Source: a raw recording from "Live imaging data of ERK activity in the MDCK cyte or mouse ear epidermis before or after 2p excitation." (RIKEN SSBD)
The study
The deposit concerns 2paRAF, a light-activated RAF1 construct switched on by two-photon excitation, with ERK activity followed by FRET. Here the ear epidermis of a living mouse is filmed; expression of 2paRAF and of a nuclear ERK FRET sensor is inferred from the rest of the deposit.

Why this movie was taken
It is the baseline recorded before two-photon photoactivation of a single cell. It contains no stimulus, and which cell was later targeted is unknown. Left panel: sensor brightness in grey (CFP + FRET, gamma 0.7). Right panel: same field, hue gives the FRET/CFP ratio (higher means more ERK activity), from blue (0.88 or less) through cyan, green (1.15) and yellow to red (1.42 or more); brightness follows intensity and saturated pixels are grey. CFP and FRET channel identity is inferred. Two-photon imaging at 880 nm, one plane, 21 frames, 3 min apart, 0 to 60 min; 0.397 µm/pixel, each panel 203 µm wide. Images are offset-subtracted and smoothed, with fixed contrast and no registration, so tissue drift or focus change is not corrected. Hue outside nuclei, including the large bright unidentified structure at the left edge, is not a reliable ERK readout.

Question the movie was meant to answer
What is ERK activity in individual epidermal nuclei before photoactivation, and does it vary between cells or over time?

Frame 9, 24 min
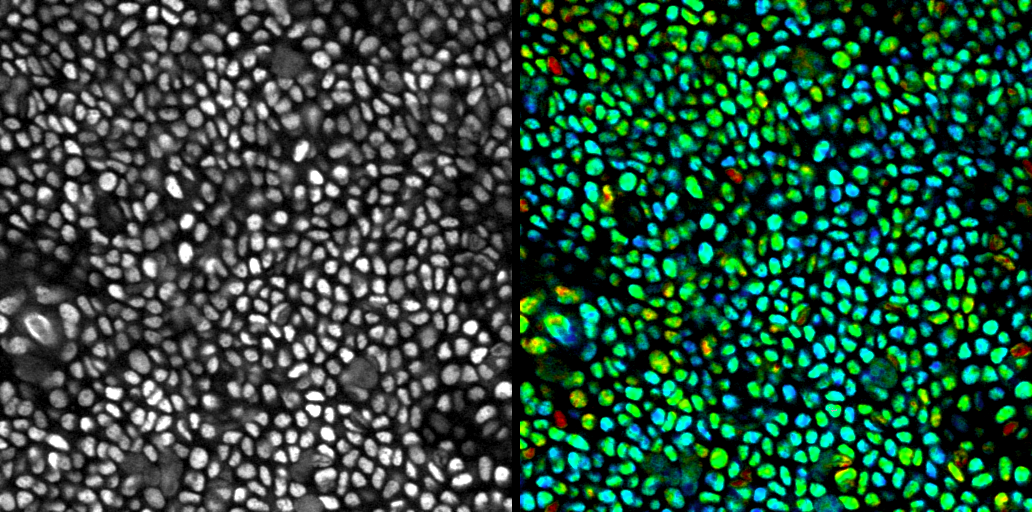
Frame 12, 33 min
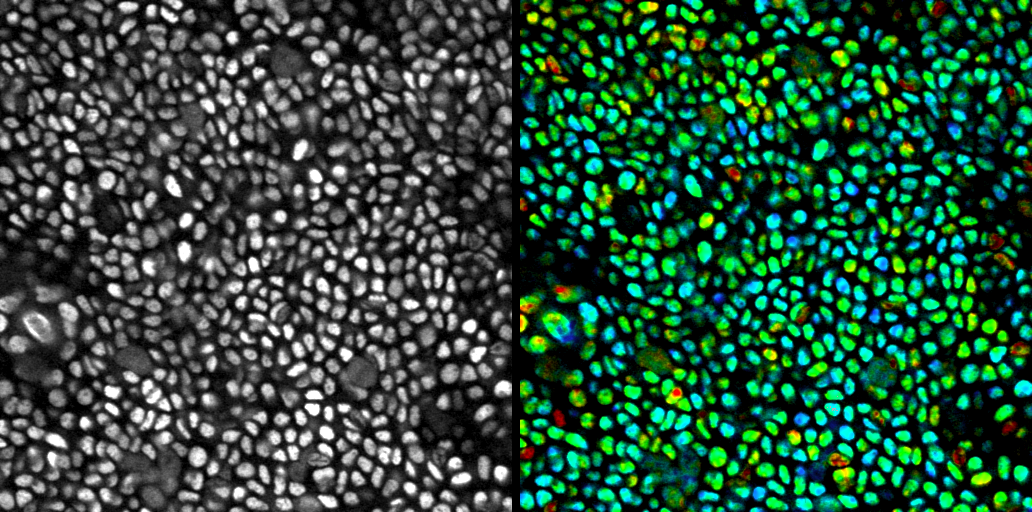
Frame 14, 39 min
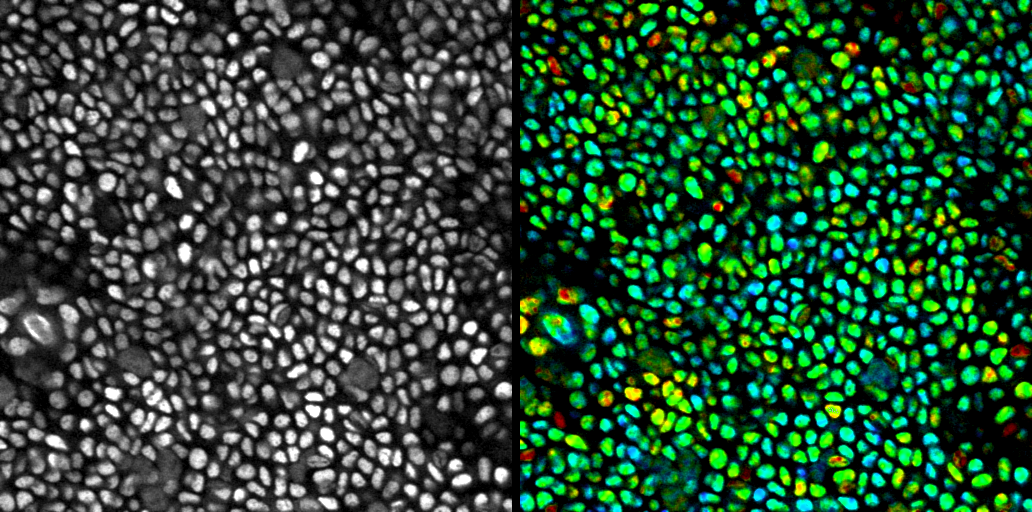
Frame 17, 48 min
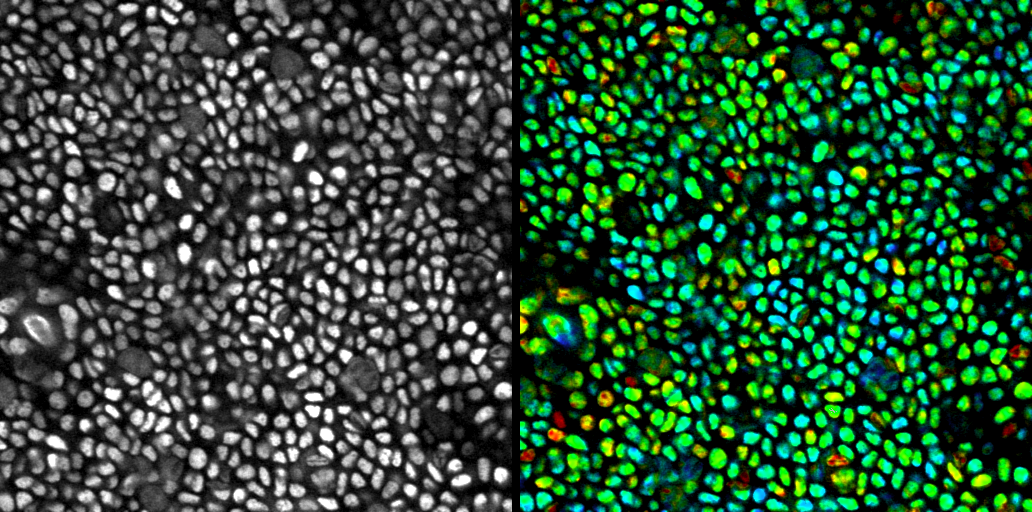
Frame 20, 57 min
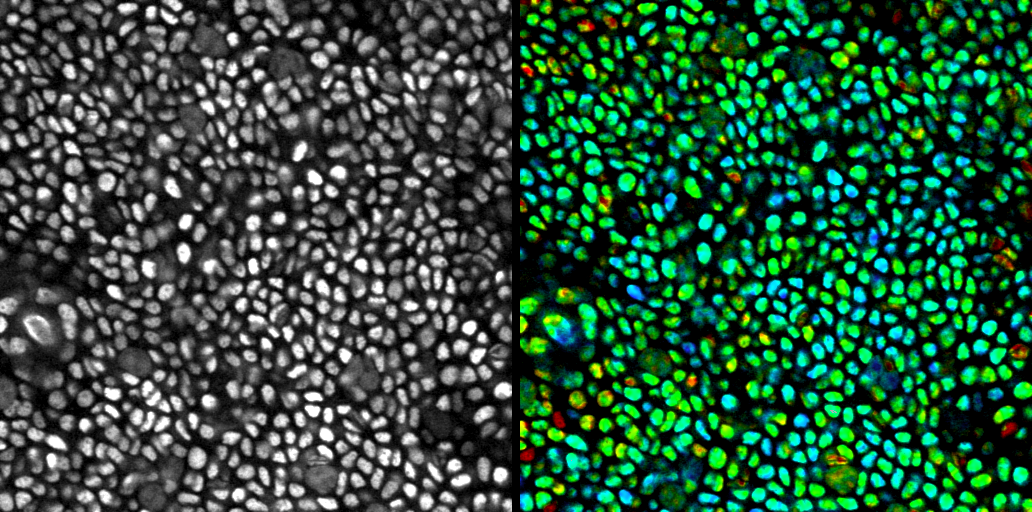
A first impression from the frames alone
Spontaneous local ERK burst that starts with one nucleus and recruits about nine. Seen: one nucleus rises at 30 min and is very high at 33 min while most neighbours are low to intermediate. It eases by 36 min as adjacent nuclei rise. About nine are high by 39 min, the group peaks near 42 min, and most recover by 48 min. Established: in mouse skin, shed EGFR ligands spread ERK activity between cells. Inference: this is a small, short spread that stops early, so the tissue can produce unaided the kind of event that 2paRAF is meant to trigger. The source cell is uncertain because no outward ring is resolved and the whole sheet also rises at this time.

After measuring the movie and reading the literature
Small spontaneous ERK burst in mouse skin
In unstimulated living mouse skin, a patch of about ten neighbouring cells briefly raised the activity of the growth signal ERK, after one or two cells in it had risen several minutes earlier; whether those cells caused the rest to respond is not shown, and larger bursts of this kind are already known.

In unstimulated mouse ear epidermis, a patch of keratinocytes briefly raises its ERK sensor ratio. At 39 min, 10 of 14 nuclei within 15 µm of the proposed first cell were raised, against 14% of 712 tracked nuclei. In a scan over frames 11-21, shuffled positions matched this count in 0.2% of runs, and its standardised score in 3%. A scan by mean ratio is weaker and only borderline. The patch peaks at 42 min and partly recovers.

The claim that one nucleus recruits the rest is not shown. Rise time does not depend reliably on distance from that nucleus (rho 0.34, p 0.22, 15 responders). It does from a second early nucleus, but not once that nucleus is dropped (p 0.10), and the outcome shifts with threshold. Ninety-three pulses elsewhere triggered no rise in neighbours. For the relay, early pulses are over-represented in the patch: 3 of 14 nuclei, matched by 2.7% of patches. Inhibitors and faster stacks are needed and absent, so EGFR-ligand spread is untested.

The first reader's account also needs two corrections. There were two early nuclei, one peaking at 27 min and the named seed climbing from 24 to 33 min. The red spot at 33 min is saturated hue over a fifth of the seed; without it the rise stays real but stops growing at 30 min.

Could processing have made this? Smoothing blends pixels within touching nuclei, and a single plane hides cells above and below. But the patch spans separate nuclei, FRET rises while CFP falls in nine of ten responders with steady brightness, and brightness-matched shuffling leaves p 0.026. The channel reconstruction is approximate and four responders may be clipped.

A large nucleus beside the patch disperses at 33 min like a cell entering mitosis. Its neighbours rise, but three other such events are silent, and one early pulse precedes it. Mitosis is therefore not supported as a trigger.

The one other movie contains spontaneous bursts, one large and cut by the frame, one compact. Bursts starting in a few cells and spreading about 48 µm over more than 100 cells are established in this tissue (PMC4337632). What is left as new is small size, from one event. The source paper was not found.

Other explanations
1. Patch answering a shared local cue nearly together, the early pulses being sporadic or first responders: about 25%. For: no reliable distance order from the seed; most of the patch rises within one or two frames; about 17% of nuclei pass the 0.08 onset test in the later part of the movie; around 93 pulses elsewhere the neighbour mean is flat (0.0115 at 3 min before, 0.0121-0.0126 at 0-6 min after), though above random places throughout (about 0.0065), so pulses cluster without triggering. Against: the excess of early pulses inside the patch.

2. Mitotic entry as the trigger: about 4%. One large nucleus by the patch disperses into a pale body at 33 min; mitosis is inferred. For: neighbours at 4-15 µm rise 0.037, 98th percentile; half-rise order fits this centre (rho 0.71, p 0.007; 0.66, p 0.018 without the nearest). Against: 1 of 4 such events only, the others at the 45th, 31st and 60th percentiles, and (372,161) pulses 6 min before dispersal.

3. Sheet-wide rise, focus or imaging light acting on 2paRAF: about 4%. Median subtraction leaves the patch and total brightness is steady; 2paRAF expression is not visible, so a local effect is untestable.

4. Noise, clipping or display: about 2%.

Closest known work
Nearest: PMC4337632 (opened; Hiratsuka 2015). Same: mouse ear epidermis, nuclear ERK FRET sensor, steady state, spontaneous burst from a few cells, amplitude falling with distance. There: radius 47.7 ± 10.2 µm, duration 30.5 ± 5.6 min, 1.5 ± 0.3 µm/min, more than 100 cells, initially almost all neighbours respond, about 50% start within 50 µm of follicles, division twice as frequent in burst areas, fewer bursts with EGFR or MMP inhibitors. It adds that it could not tell whether inhibitors block the initiator or the spread, and contrasts spread over a few cells in culture. Differs here: about ten cells within about 15-20 µm, neighbours respond incompletely, no ring resolved, 2paRAF background. Left as possibly new: only the small size in vivo.

PMC6387119 (opened, a check, passages only): review; passages read describe wound-edge waves, not small bursts.

PMC7395546 (not opened; abstract): pulsatile ERK in human epidermal stem cells in culture; no local burst in the abstract.

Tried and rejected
Sheet-wide rise as sole cause: patch survives median subtraction. Brightness-dependent noise: p 0.026 when shuffling within brightness classes. Saturated hue making the seed: rise survives its removal. Mitosis as general trigger: 3 of 4 events silent. Any pulse recruiting neighbours: not seen for 93 pulses. Leftward continuation to (422,87) at 51 min: local cluster at 10 µm (0.143 against 99% limit 0.138), link not established.

